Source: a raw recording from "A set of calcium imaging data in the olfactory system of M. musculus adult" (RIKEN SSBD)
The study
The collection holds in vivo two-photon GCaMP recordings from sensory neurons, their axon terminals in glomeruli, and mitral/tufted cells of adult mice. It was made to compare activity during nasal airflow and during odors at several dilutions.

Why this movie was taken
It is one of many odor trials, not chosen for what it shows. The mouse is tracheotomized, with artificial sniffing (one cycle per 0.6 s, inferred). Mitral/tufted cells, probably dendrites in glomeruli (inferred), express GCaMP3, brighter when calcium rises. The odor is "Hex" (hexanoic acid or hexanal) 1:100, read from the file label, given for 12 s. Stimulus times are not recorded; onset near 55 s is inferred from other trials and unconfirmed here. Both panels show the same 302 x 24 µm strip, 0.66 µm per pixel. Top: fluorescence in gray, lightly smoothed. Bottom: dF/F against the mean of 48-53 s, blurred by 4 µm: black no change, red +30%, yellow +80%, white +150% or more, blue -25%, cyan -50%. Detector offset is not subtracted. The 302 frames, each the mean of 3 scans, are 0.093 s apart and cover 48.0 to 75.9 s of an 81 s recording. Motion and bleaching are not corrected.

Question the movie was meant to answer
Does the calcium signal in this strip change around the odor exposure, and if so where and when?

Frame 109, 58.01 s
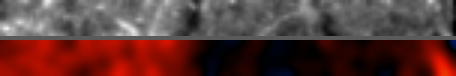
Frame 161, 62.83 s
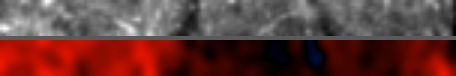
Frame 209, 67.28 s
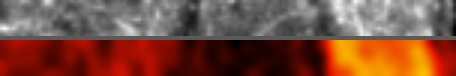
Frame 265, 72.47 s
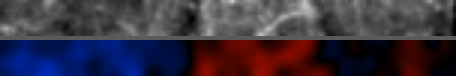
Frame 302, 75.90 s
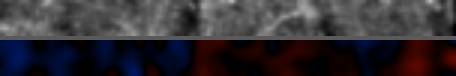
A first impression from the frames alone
A weak responder is recruited sniff by sniff, then nearly doubles its calcium at the expected odor end. Seen: these dendrites are only about 6% up for more than 5 s after the edge process switches on. They then climb in a staircase to about 45%, jump to 82% at 67.74 s, and fall to about 20% by 69.5 s. Established: glutamate input to mitral/tufted dendrites can build up over inhalations (PMC8059884). Inference: the staircase and the final jump may have different causes, because the slope changes abruptly at about 67.2 s, roughly 12 s after the first odor response. Candidates for the jump are an off-response, release from lateral or periglomerular inhibition, relief of a high-concentration block as odor dilutes, or a pressure change at the valve. The earlier summary says three related trials show the same order.

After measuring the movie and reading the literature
Odor response surges as the odor ends
In one patch of a mouse's smell-processing brain region, the response to a 12-second odor grows slowly from sniff to sniff, then jumps by about half in a single sniff around when the odor should end, before fading, in all four recordings examined of that same patch.

What cannot be tested comes first. Valve times are unrecorded, every trial lasts 12 s, and there is no clean-air blank, so 'odor end' is inferred and the cause of the surge is untested.

What is seen is firm. The far territory (mitral/tufted dendrites, inferred) stays at 5-8% for 5.6 s after the edge process turns on. It then climbs with the artificial sniffs to about 47%, jumps to 79% at 67.74 s and is back to 19% by 69.2 s. In 4 of 4 trials of this one field in one mouse, the largest step is at sniff 20 after onset: 19-24 points against a previous maximum of 8-12. It lies above linear and quadratic extrapolation of the staircase in 4 of 4, in both halves of the territory, and appears at the same sniff in the gray panel without colour inversion. Onset varied by almost a second, yet the surge began 11.96-12.05 s after it each time. Motion is at most 0.2 um in the three trials printed, and the left territory falls as far rises. Averaging three scans could only soften a jump.

The inference that staircase and jump differ in cause is partly supported. The slope breaks abruptly, the surge map correlates only moderately with the staircase map, and the mid territory switches on in the same sniff in 4 of 4. Against it, the sniff troughs do not reliably vanish: trial 12 shows no loss, so I dropped that argument. Indicator nonlinearity could account for part of the map difference.

Release from inhibition by the left territory is weakened but not excluded. Its sniff-20 mean is near normal in 4 of 4 and collapses in sniff 21. Its sniff-20 peak, however, is already lower in 4 of 4, the lead of the far surge is clear in only 2 of 4 trials, and rising calcium is seen sooner than falling calcium. Unseen inhibition, relief of a high-concentration block and a valve pressure change also survive. A changed sniff rhythm does not.

Both halves are known kinds. PMC8474650 found ON+OFF responses in 28 of 500 mitral/tufted glomerular measurements. PMC8059884 reports facilitating responses, including to hexanoic acid. PMC3578271 verified OFF cells by varying duration, and PMC6397952 reports decrement-selective mitral/tufted cells. What remains new is the sniff-resolved combination in one territory: a 12 s staircase capped by a one-sniff surge. The probable source paper (Iwata et al. 2017, inferred) could not be read and may plot these trials.

Next test: vary odor duration and dilution with recorded vapour, add clean-air valve blanks, and image sensory axons in the same glomerulus.

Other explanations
1. Release from inhibition driven by the visible left territory. Against: the sniff-20 mean of left is within 1.2 SD of sniffs 15-19 in 4 of 4 trials and collapses only in sniff 21. For: its sniff-20 peak is already below the mean of sniffs 15-19 in 4 of 4 (z -3.2, -2.1, -1.3, -0.9), and it leaves its own template by 2 SD at sniff 20.3, 20.5, 21.1, 21.0, while far does so (3 SD) at 20.2, 20.0, 20.4, 20.0. The lead is thus under one sniff, only about 0.1-0.5 sniff in two trials, and calcium indicators show rises faster than falls. Weakened, not excluded: 0.2. Any inhibition release, including unseen glomeruli or periglomerular cells: 0.35.

2. Relief of high-concentration block or antagonism as odor dilutes. For: weak early response at 1:100; surge while left response only begins to fall. Against: the staircase rises during odor. No dilution series: 0.25.

3. Valve pressure or flow transient. For: mid and far change in the same sniff. Against: continuous sniff timing, left not enhanced. Untested without a blank: 0.2.

4. Odor bolus at switching. For: edge sniff-20 mean is up 2.0, 1.9 and 4.0 SD in 3 of 4. Against: trial 11 edge -0.2 SD, and left does not rise in any of 4: 0.1.

5. Last step of the same facilitation. Against: extrapolation fails in 4 of 4: 0.1.

6. Motion, focus, gain, averaging or clock artefact: 0.02.

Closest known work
Nearest: PMC8474650 (opened). Two-photon mitral/tufted glomerular imaging: 28/500 measurements had ON and OFF responses, 2/500 OFF only, some rose slowly; such complex dynamics were not seen in sensory input. Same: cell class, compartment, ON+OFF in one glomerulus. Left as new: a sniff-resolved 12 s ramp capped by a one-sniff jump, in one territory. Its example traces were not viewable, so one could resemble this.

PMC8059884 (opened): facilitating glutamate and calcium responses, including to hexanoic acid, and slowly increasing responses in weak glomeruli at high concentration. Matches the staircase; no terminal surge in the passages read.

PMC3578271 (opened): OFF calcium responses in juxtaglomerular cells, proven by varying duration, the test missing here.

PMC6397952 (opened): mitral/tufted cells selective for concentration decrements on the time scale of a sniff.

PMC4219419 (opened): occasional mitral OFF responses and slow rises; none in almost 1000 external tufted cell-odor pairs.

PMC8127944 (opened): cites rebound excitation after inhibition in tufted cells.

PMC3610170 (opened): apparent offset responses from sniff bursts; steady artificial sniffing argues against that here.

PMC11908152 (opened): non-monotonic glomeruli; the searched terms found no offset passage.

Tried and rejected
- Loss of sniff troughs during the surge as evidence for a second process: dropped; trial 12 shows no loss and trials 14 and 15 overlap the sniffs before.
- A full one-sniff lead of far over left decline: narrowed; left peak is already lower in sniff 20 in 4 of 4.
- Change of sniff rhythm at odor end: rejected. An earlier phase fit hit its search bound and was redone over a wider range.
- Motion or global brightening: rejected, with motion unprinted for trial 15.
- Fixed-clock event: rejected, the surge follows each trial's onset.
- Projection, averaging or excerpting: each frame averages 3 scans (0.093 s) and the strip is one plane. Averaging can only soften a jump; the unblurred-dF/F gray panel shows it in 4 of 4, and the excerpt runs about 8 s past it.
- Cleft as null control: abandoned, blurred far signal.
- Absolute dF/F from gray: not used, display offset unknown.

